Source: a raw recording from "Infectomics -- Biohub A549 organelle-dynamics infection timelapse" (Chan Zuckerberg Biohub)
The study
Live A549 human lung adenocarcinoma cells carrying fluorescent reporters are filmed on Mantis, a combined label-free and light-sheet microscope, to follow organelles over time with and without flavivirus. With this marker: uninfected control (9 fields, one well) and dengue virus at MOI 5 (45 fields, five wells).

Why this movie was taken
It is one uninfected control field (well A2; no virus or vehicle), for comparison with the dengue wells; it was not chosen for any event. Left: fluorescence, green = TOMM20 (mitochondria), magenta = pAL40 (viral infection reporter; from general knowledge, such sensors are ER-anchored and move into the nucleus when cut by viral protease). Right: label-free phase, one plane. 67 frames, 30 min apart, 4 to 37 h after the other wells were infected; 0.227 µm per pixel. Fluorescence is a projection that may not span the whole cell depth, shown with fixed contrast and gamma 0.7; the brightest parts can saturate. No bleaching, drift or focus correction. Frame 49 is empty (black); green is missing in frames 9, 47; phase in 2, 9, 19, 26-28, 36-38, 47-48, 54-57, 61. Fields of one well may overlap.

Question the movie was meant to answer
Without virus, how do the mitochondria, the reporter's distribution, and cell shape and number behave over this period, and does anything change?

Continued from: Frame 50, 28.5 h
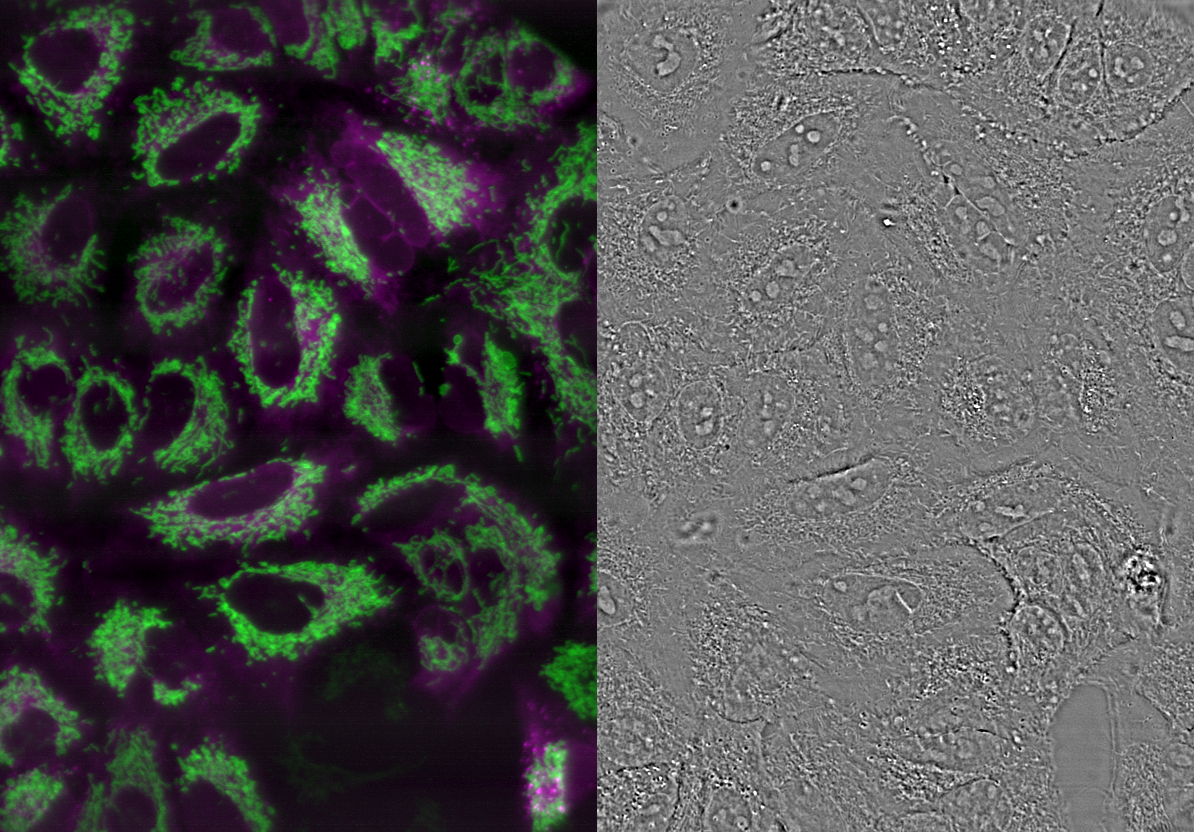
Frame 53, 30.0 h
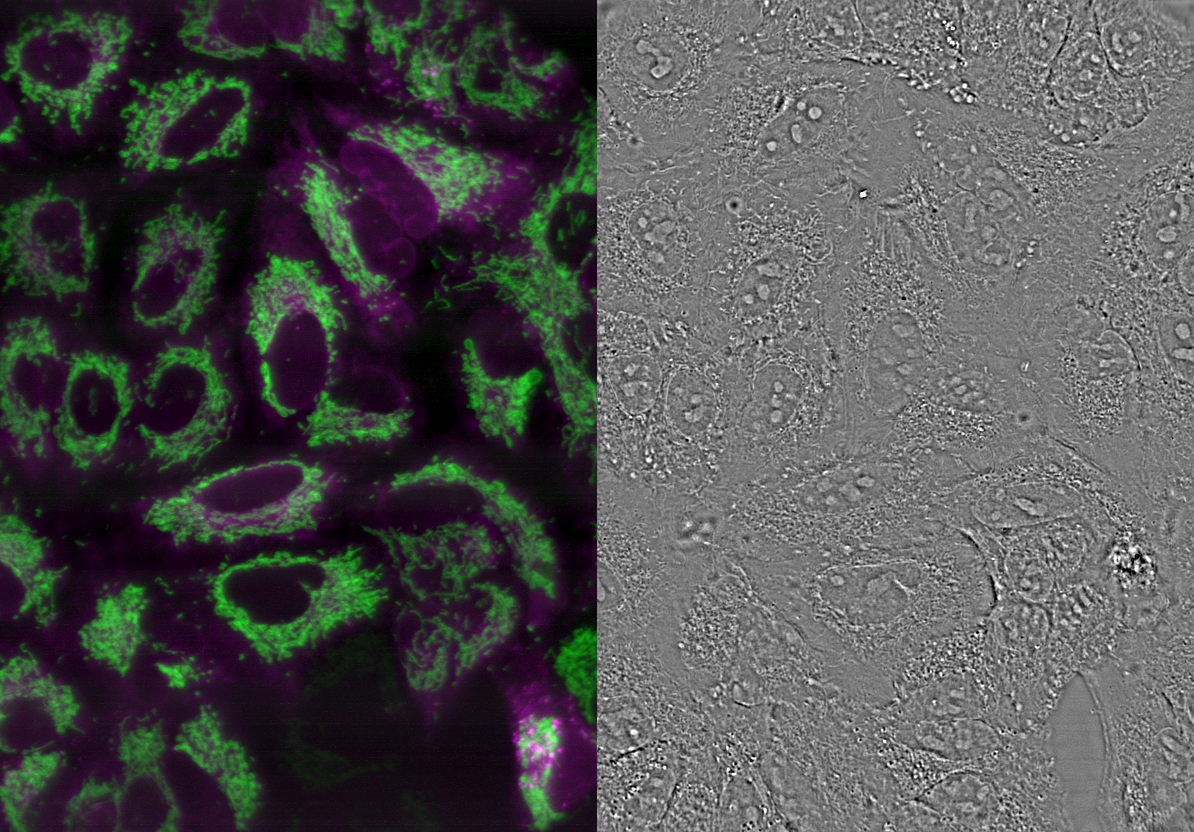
Division continues under the crescent while its neighbours rearrange their interiors. The second wedge cell, whose nucleus stayed intact while its neighbour divided, became a domed, sharply bordered body at 29.0 h, with broken-up mitochondria around a dark pAL40 hole. At 29.5 h its mitochondria lay in two separate masses, and by 30.0 h phase shows about four nuclei there besides the crescent's own. It probably divided too, about 1 to 1.5 h after its neighbour, and such asynchrony favours separate, overlapping cells.

In the central cell, mitochondria surrounded the nucleus at 28.5 h. By 30.0 h the nucleus lies toward one pole with a dense mitochondrial cap at the other and only a thin strand along its side. Cytoskeletal forces shifting the nucleus probably caused this, since the mitochondria remain elongated. Both daughters of the ring cell swung their networks from beside the nucleus to beneath it, so the post-mitotic asymmetry was only briefly aligned with the division axis.

The remaining gap is narrowing as its right-hand cell, rich in pAL40 puncta, spreads. The flattened cell's daughter nuclei keep their rims, without nuclear accumulation.

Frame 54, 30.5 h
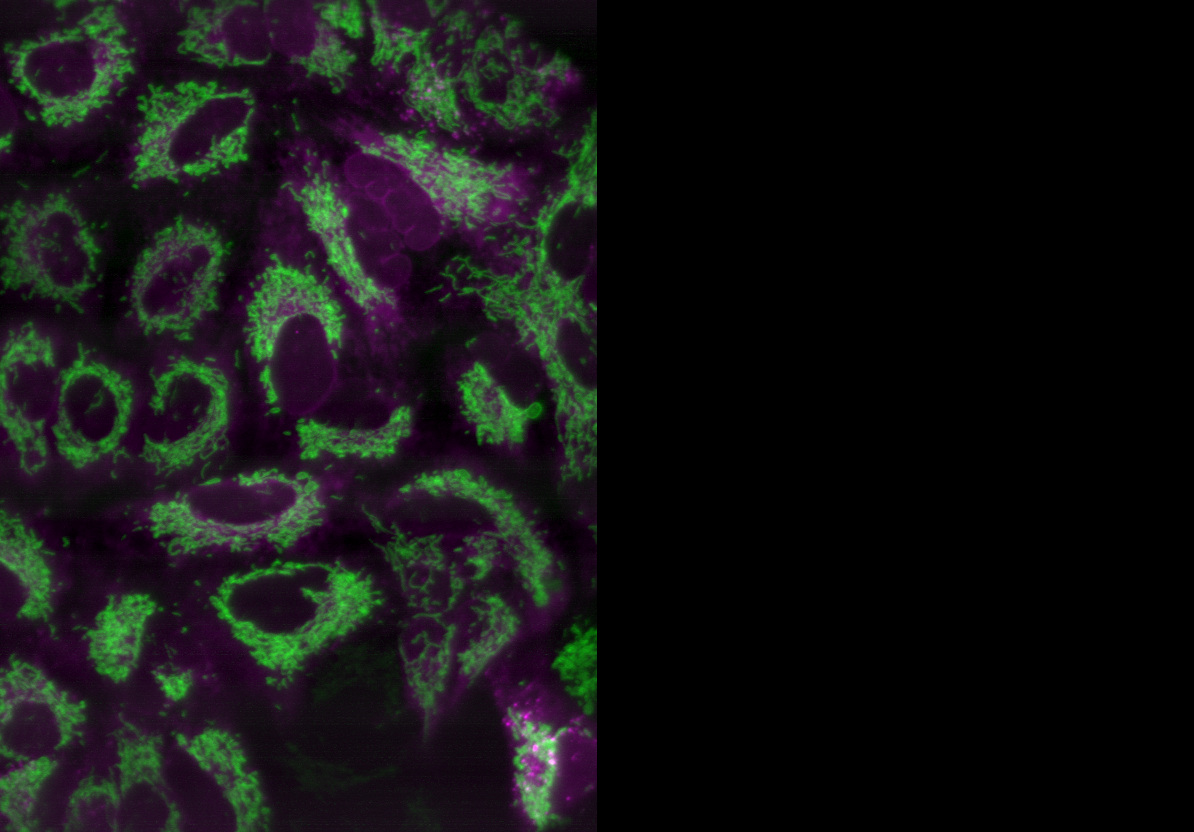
The cells remain in interphase, and the central cell's mitochondria are becoming more polarized. Its thin strand along the nucleus has shortened and broken into pieces, leaving the lower nuclear pole bare with a faint pAL40 rim, while the dense cap stays at the opposite pole. The lens-shaped cell below has also lost part of its thin strand over the nucleus. Such strands probably open through local fission, or sliding along microtubules, because the main networks remain elongated and connected.

The ring cell's daughters keep their mitochondria beneath the nucleus. One still carries a hollow, ring-like mitochondrion at the tip of an arm, an isolated shape rather than general swelling.

Under the crescent, mitochondria now separate into distinct clusters with clear lanes between them, further supporting several crowded cells, though phase is missing.

pAL40 rims outline the flattened cell's daughter nuclei as several lobes, including a small rounded one. Similar lobes have been outlined since about 19 h, so irregular nuclear shape is likelier than a focus change. The lobes remain dimmer than the cytoplasm, and there is no population-wide nuclear rise.

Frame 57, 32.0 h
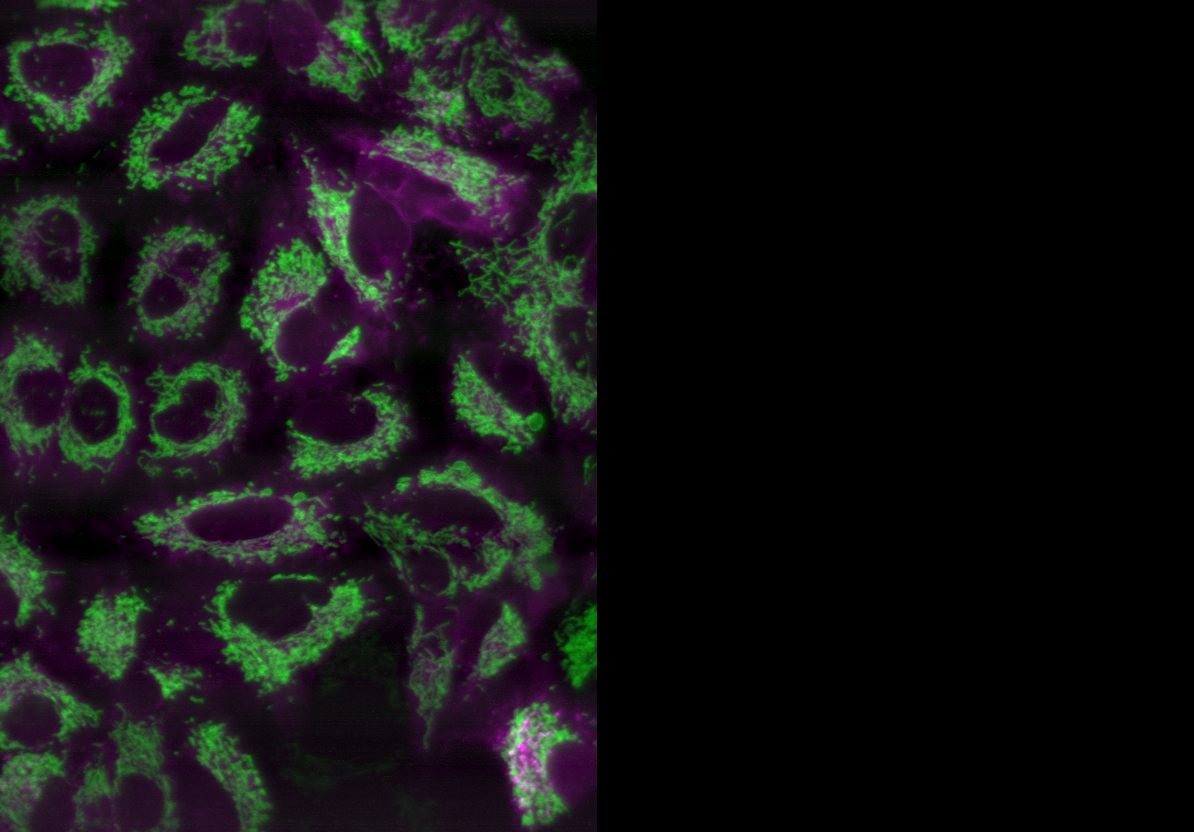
The cells remain in interphase, with no rounding or fragmented TOMM20 pattern typical of their mitoses, while the central cell partly reverses its polarization. Its mitochondrial cap sends an arm along the previously bare side of the nucleus by 31.5 h, and by 32.0 h a compact cluster there appears separated from the cap. Microtubule transport followed by thinning or local fission of the link could produce this, though the link may simply lie outside the projection.

The ring cell's daughter just below converts its bar of mitochondria into a cup around the nucleus. The lens-shaped cell re-closes its ring, whereas the cell beneath it keeps only an isolated strip across its upper nuclear side. Such opposite changes again favour local remodelling over shared stress. The other ring-cell daughter still carries its hollow mitochondrion.

About 15 h after division, one of the flattened cell's daughters has a nucleus that looks smooth and oval, while pAL40 lines still cross its sister's. The lobing therefore varies between sisters and over time. Both nuclei remain dimmer than their bright cytoplasm.

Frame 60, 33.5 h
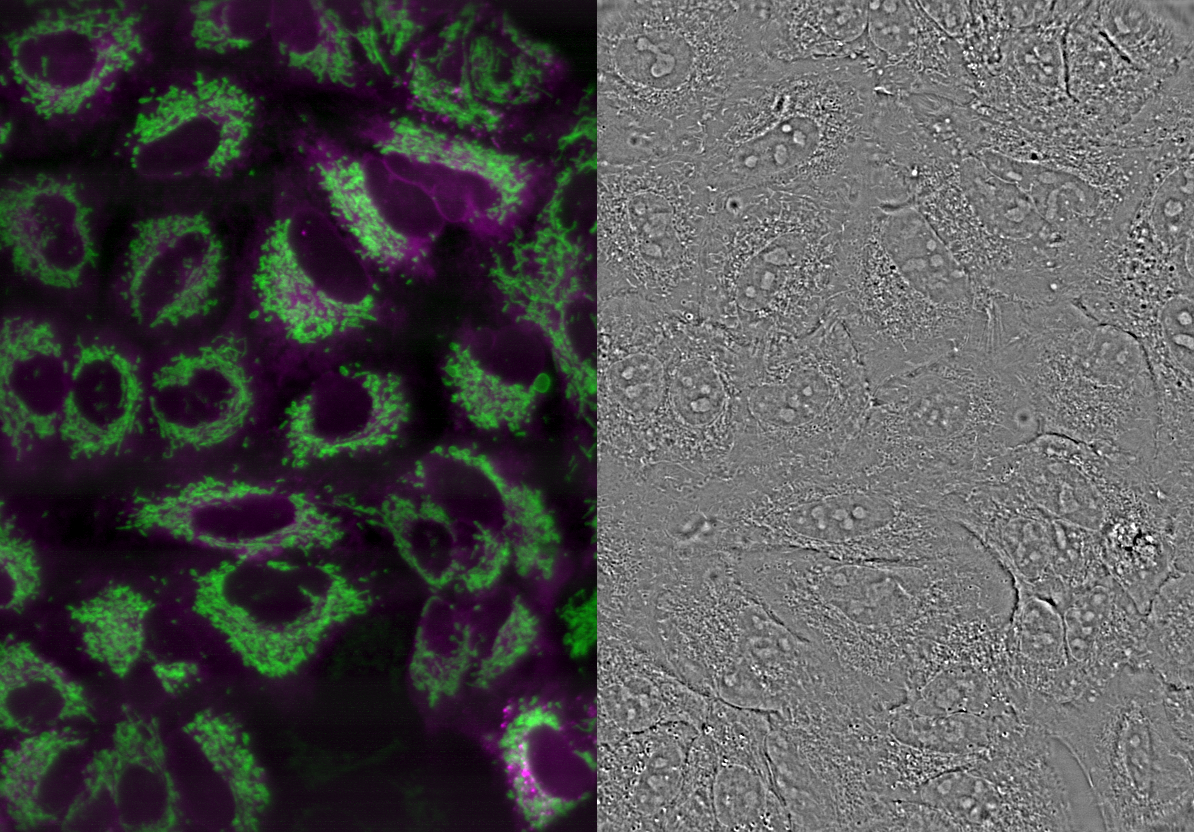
The central cell has reversed its polarity while staying in interphase. At 32.0 h its nucleus sat at the lower pole beneath the mitochondrial cap. By 32.5 h mitochondria lined one flank and curved under an elongated nucleus, and by 33.0 to 33.5 h most lay below and beside a nucleus now toward the opposite pole. The separate cluster was gone by 32.5 h, perhaps rejoining the network. Microtubule motors or actomyosin flow probably moved nucleus and mitochondria relative to each other, since the network remains tubular and phase shows intact nucleoli.

Neighbours differ: the upper-left cell's ring opens on its lower side, while the cup in the ring cell's daughter rises around its nucleus. The other daughter's hollow mitochondrion persists.

About 16.5 h after division, pAL40 rims again outline rounded lobes in the flattened cell's daughters, and phase shows curved nuclear outlines, which supports irregular nuclear shape. Nuclear signal stays below that of the cytoplasm, as in other cells.

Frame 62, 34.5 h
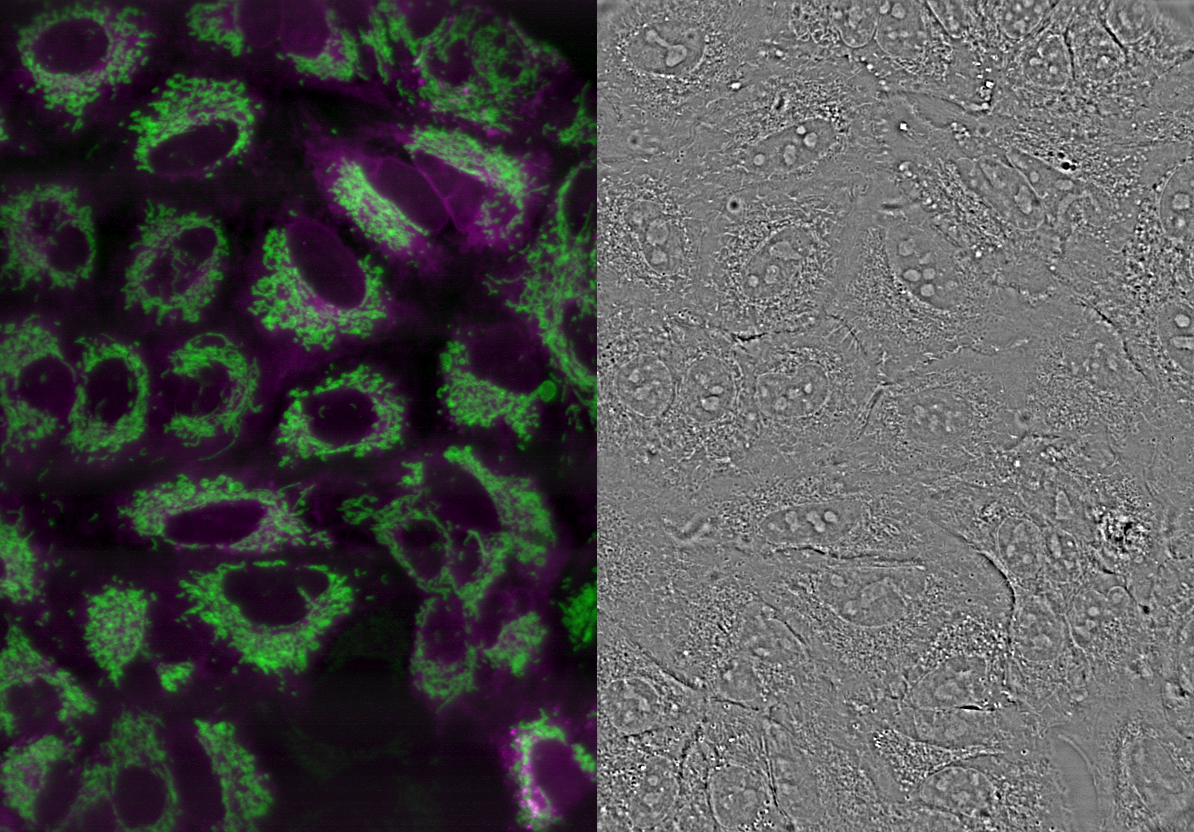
The cells remain in interphase and keep redistributing their mitochondria: phase at 34.5 h shows intact, nucleolus-bearing nuclei and no rounded cell. The ring cell's daughter below the central cell completes its enclosure, its cup open above the nucleus at 33.5 h, bridged by small separate mitochondria at 34.0 h and closed by 34.5 h. Pieces probably travelled around the nucleus on microtubules, then perhaps fused. The central cell keeps its new polarity as an arm advances up the other nuclear flank, while mitochondria at its outer margin look more looped. Its left-hand neighbour opens its ring and extends long, thin tubules around the edge, so the looping is not a shared response. The other ring-cell daughter retains its hollow mitochondrion.

Under the crescent, one sharply bordered cell has flattened and its mitochondria now surround its nucleus more fully, consistent with respreading in the crowd.

The flattened cell's daughter nuclei look smoother about 17.5 h after division and remain dimmer in pAL40 than their cytoplasm, without a population-wide rise.

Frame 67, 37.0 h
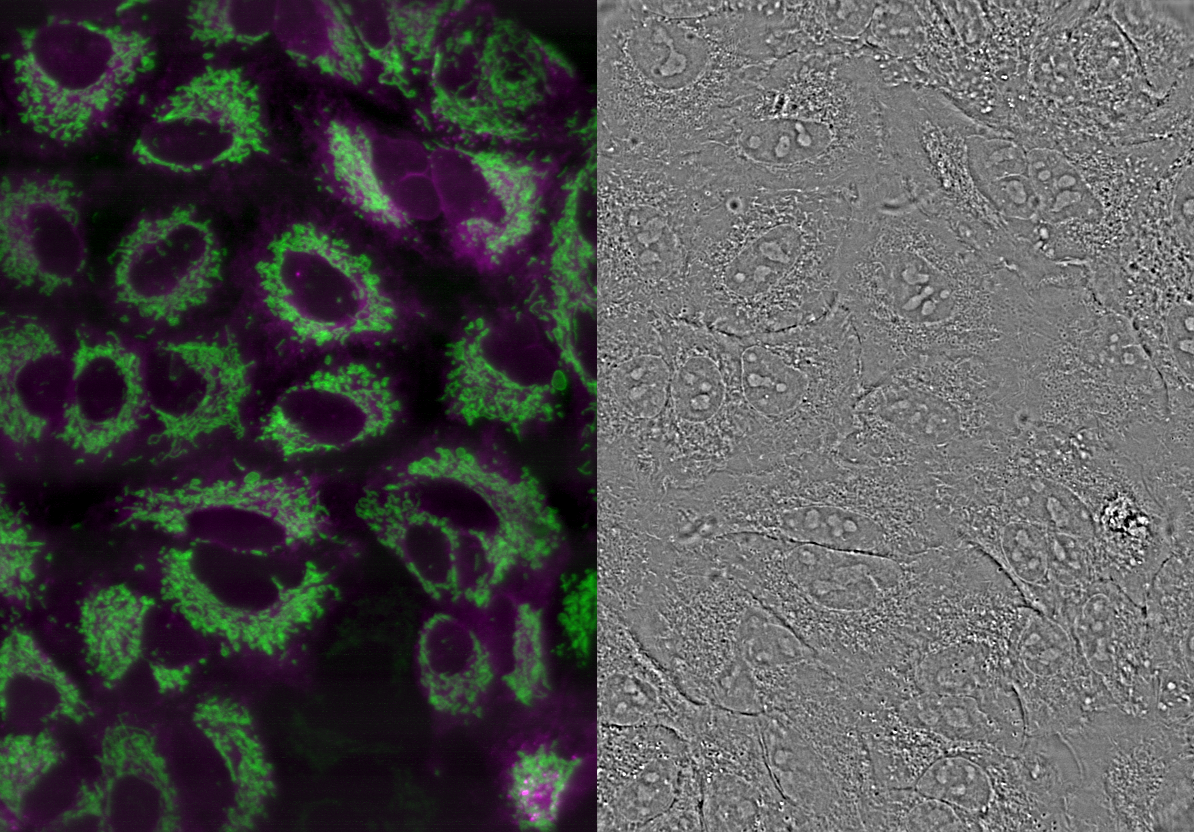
The cells end the movie in interphase, still moving mitochondria around nuclei. The central cell loses the polarity it kept at 34.5 h: an arm rises along the open flank by 35.0 h, closes into a ring by 35.5 h and stays closed, so its asymmetry was transient. The lens-shaped cell and the one beneath it instead thin the mitochondria along their shared border, the lower cell's strip giving way around 35.5 h. Their nuclei now face each other across the border with networks on the far sides, perhaps through nuclear movement or microtubule transport. The other ring-cell daughter still carries its hollow mitochondrion.

The bright pAL40 cell at the lower right becomes a compact mitochondrial cluster with no nuclear clearing. Phase shows no rounded body, so displacement or focus explains this better than mitosis.

The flattened cell's daughters keep rims around lobed nuclei about 20 h after division, a small rounded lobe among them. Their nuclear pAL40 is 0.3 to 0.4 of the cytoplasm, like their neighbours', so uninfected cells end without nuclear accumulation.

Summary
Uninfected A549 cells spread, divide and repeatedly reposition their mitochondria for 33 h. In interphase, TOMM20 marks networks packed around the nucleus, with short pieces reaching the thin periphery. Entry into mitosis rounds the cell and breaks the network into short pieces around a clearing. Both daughters inherit mitochondria and rebuild elongated, perinuclear arrays within about 1–1.5 h, probably through Drp1-type fission followed by refusion, although neither was measured.

Divisions came at about 5–6 h, in a cluster from 11.5 to 20 h that includes a top right cell at 18.5 h, and at 27–29.5 h, with likely ones cut off by the field margins between, notably at 24–26 h. No division was followed after 29.5 h. The daughters and spreading neighbours had largely filled the open substrate by 37 h. Between divisions, arcs of mitochondria opened and closed around nuclei over hours, often differently in neighbours, which suggests local transport or nuclear movement rather than a shared stress. pAL40 stayed mainly cytoplasmic, with nuclei typically at 0.2 to 0.6 of the perinuclear level.

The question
The movie answers it partly. Without virus, cells remain healthy-looking and multiply: phase at 4.0 h shows open substrate, and at 37.0 h a nearly continuous layer with nucleolus-bearing nuclei. Mitochondria stay mostly elongated and perinuclear (4.0, 13.5, 22.5, 30.0 h), apart from brief mitotic fragmentation (11.5, 14.0, 19.5, 27.5 h). pAL40 shows no lasting nuclear accumulation; in one dengue field of the same dataset, five positive nuclei at 13.5 h were about 4 to 8 times brighter than their cytoplasm. The brightest pAL40 falls by about half by 37 h and mean TOMM20 by about a third, but uncorrected bleaching and focus prevent reading this as reporter loss. One field, cells crossing its edges, missing phase and a partial-depth projection preclude reliable growth rates and mitochondrial mass. By itself it cannot show what dengue changes.

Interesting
First, the flattened upper cell, which carries more pAL40 than its neighbours, gave daughters whose closely apposed nuclei are crossed by bright rims from about 19 h to 37 h, as if lobed, with a small rounded lobe at times. Their nuclear signal looks high only because the cytoplasm is bright. Chromosome missegregation, a micronucleus, faulty envelope reassembly or incomplete cytokinesis could explain the shape. I am fairly sure of the rims, but unsure of the cause. Optical sections with lamin, DNA and membrane markers would test it.

Second, mitochondrial asymmetry reverses: the ring cell opened by 22.5 h and closed by 26.5 h; the central cell polarized by 30.0 h, reversed by 33.5 h and enclosed its nucleus by 35.5 h. I am confident in the movement, not the mechanism. Faster imaging with microtubule and nuclear markers, with and without nocodazole, would help.

Third, mitochondria at some outer margins look blunter or more looped at 37.0 h than at 22.5 h. Crowding, light stress or focus could cause this; my confidence is low. Volumetric imaging at lower light doses and controlled densities would separate them.

